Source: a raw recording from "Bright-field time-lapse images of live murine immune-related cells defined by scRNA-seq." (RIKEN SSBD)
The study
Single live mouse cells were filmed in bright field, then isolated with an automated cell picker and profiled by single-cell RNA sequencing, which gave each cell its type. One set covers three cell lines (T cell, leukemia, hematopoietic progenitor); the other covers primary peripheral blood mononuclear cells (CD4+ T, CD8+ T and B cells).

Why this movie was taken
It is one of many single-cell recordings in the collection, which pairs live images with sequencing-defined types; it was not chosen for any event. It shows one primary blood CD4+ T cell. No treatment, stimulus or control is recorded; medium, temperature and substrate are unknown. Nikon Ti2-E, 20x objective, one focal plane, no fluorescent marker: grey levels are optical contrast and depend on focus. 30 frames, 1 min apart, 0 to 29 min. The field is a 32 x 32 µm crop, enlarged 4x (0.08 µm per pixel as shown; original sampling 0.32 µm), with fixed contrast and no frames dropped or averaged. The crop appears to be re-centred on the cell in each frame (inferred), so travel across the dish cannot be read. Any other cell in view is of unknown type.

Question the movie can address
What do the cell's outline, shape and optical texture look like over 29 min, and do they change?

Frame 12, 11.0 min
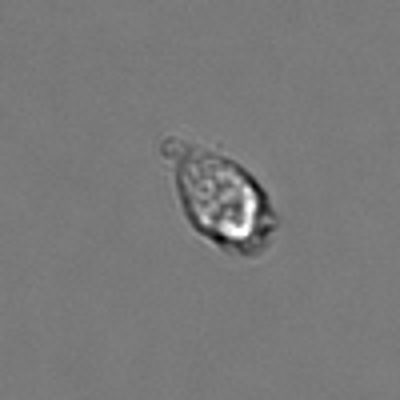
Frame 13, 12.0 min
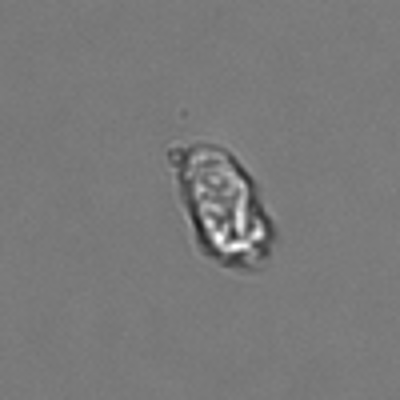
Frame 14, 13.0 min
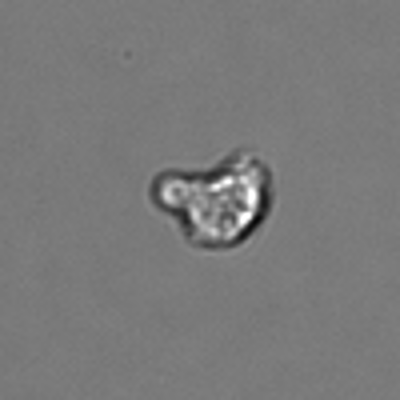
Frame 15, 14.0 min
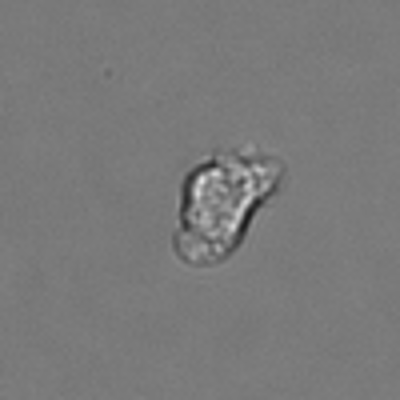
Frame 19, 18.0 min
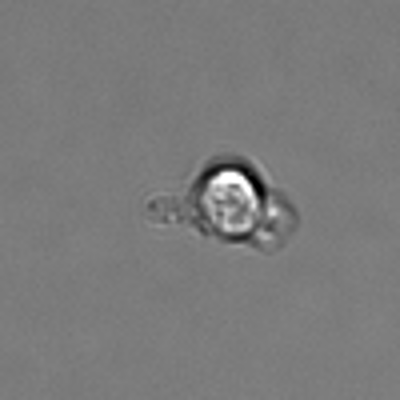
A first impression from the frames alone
The uropod may have been dissolved and rebuilt at a new site during the sharpest turn. A thick knob with a continuous edge at 13 min gives way to a broad pale lobe at another place on the margin (14 min), then to faint, nearly parallel strands below a smooth rounded body (15 min), and only at 16 min to a single pointed tail. The stationary speck visible from 10 to 15 min independently supports a path change of about 90-120 degrees across these minutes. The 15 min strands look unlike the usual knob or taper and could be retraction fibres from the withdrawing lobe. Inference: the cell may briefly have lacked a proper uropod and made a new one, instead of swinging the old one round. That would be repolarisation without stopping for long. Lateral sliding of one uropod remains possible.

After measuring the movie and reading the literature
T cell's tail shifts during a sharp turn
In one crawling blood T cell, the tail lost its narrow shape in a single frame as the cell slowed and turned by nearly 120 degrees, but one picture a minute cannot show whether the old tail slid round or a new one was made.

A crawling T cell carries a narrow tail, the uropod, behind its body. In a sharp turn the tail may slide round the margin or be withdrawn and made anew. The first reader suspected the second at 13-16 min. The test that would decide, fast imaging with rear and centrosome markers, cannot be run on this movie, so the mechanism stays open.

What is seen, in one cell and one turn, is a dark-edged knob, a pale blunt lobe, a faint tail and a pointed tail in successive minutes. The crop hides travel, but background texture registers in 29 of 29 intervals and agrees with the stationary speck in 5 of 5, even with the speck masked. The cell slowed from about 11 to 2.4 um/min, its slowest step, and its heading changed by 118 degrees over two intervals.

The rear moved round the cell in order, by 44, 64 and 20 degrees, then back by 53. Two swings elsewhere, of 68 and 58 degrees, have a tail visible at both ends, and rear-tip travel during the turn was ordinary. The almost equally abrupt turn at 16 min (-78 degrees) took place at full speed with a tail before and after, so sharp turning does not require tail loss. The strands at 15 min resemble tails at 1, 22 and 23 min, and the rear tip lies about 10 um from the lobe, so fibres left in place are unlikely.

Some measurements do not help this reading. Looking through all 30 frames, only 14 min lacks a visible narrow tail, and that is the slowest moment. The rear also lagged the path by 42 and 33 degrees at 13-14 min, against a median of 13. I first took the lobe's position on already covered ground as evidence for a trailing rear. A control shows the same in seven other frames, and a rebuilt rear could do likewise, so I withdraw it. Nor does rear width make 14 min exceptional: it ranks second to sixth of 30.

I favour an ordinary trailing rear at about 70%, rebuilding at about 20% and a focus effect at about 10%. One-minute sampling can make a slide look like a jump.

None of the five other movies repeats it, and four could not have. The record reports none of it. The nearest paper opened describes transient, retracting uropod-like protrusions in turning T cells after microtubule loss. What remains new is at most one untreated, unmarked example.

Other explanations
1. Uropod dissolved and rebuilt at a new site, about 20%. For: knob site empty at 14 min, blunt rear with no visible neck at the slowest moment, tail back by 15 min. Against or neutral: no rear marker; rear width at 14 min is not an outlier; 2 comparable bearing swings and the -78 deg turn have tails visible before and after. Footprint overlap no longer counts against it.
2. Focus or tilt hides or reshapes the same tail, about 10% as the main cause. For: single focal plane; rim contrast varies strongly (18, 29 min); faint tails elsewhere. Against: the rear's bearing changes as well as its contrast.
3. 15 min strands are retraction fibres left by the lobe (separate claim, below 10%). Against: rear tip about 10 um from the lobe site, only 6% of the rear cap inside the earlier footprint (range 0-18% with registration jitter), similar tails at 1, 22, 23 min. Dragged fibres are not excluded.
4. Processing artefact: no averaging or projection over time or depth is recorded. Cropping removes travel, but registration restores it and the speck agrees; it cannot make the turn. The 4x enlargement smooths detail (original 0.32 um), so strand fine structure is near the limit, and 1 min sampling can make a continuous slide look like a jump.

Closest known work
Nearest: PMC2808253 (opened; CCRF-CEM T cells, human T-lymphoblasts): nocodazole causes frequent turning, with small uropod-like protrusions that form transiently and retract. Same: T cells turning with an unstable rear. Differs: drug-induced, many cells, uropod proteins imaged. Left as new: at most one untreated primary CD4+ example, without markers.
PMC8595366 (opened; neutrophil-like HL60): polarised neutrophils often steer the front through a U-turn instead of repolarising; induced reversal is commoner in weakly polarised, slower cells. Same: the alternatives and the link to slow speed. Differs: cell type, channels, optogenetics.
PMC2276041 (opened; T cells in collagen): rapid directional oscillation; uropod about 3-5 um long. Differs: 3-D; no rear rebuilding in the passages read.
PMC9090490 (opened; mouse cytotoxic T cells): run-and-stop shape cycles, a turning motif, the uropod as a diffuse region. Differs: 3-D light-sheet, CD8.
PMC2928276 (not opened, abstract only): T cells without a uropod after receptor activation. Differs: stimulus-induced stop.

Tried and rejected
Footprint overlap as evidence against a rebuilt rear: withdrawn, since 7 other frames show the same and a rebuilt rear could too. Rear width as proof that 14 min is exceptional: failed, rank 2-6 of 30. Automatic tail finder picked the front in 3 frames (8, 14, 17 min), which were restricted to chosen sectors. Speck refinement at 11 min locked onto the cell edge, so the 11 min outline in the a check overlay should be ignored; a check used the original position, confirmed by background. Fibres left in place: not supported. Strand uniqueness: not supported. Other movies as replicates of the turn: none suitable.

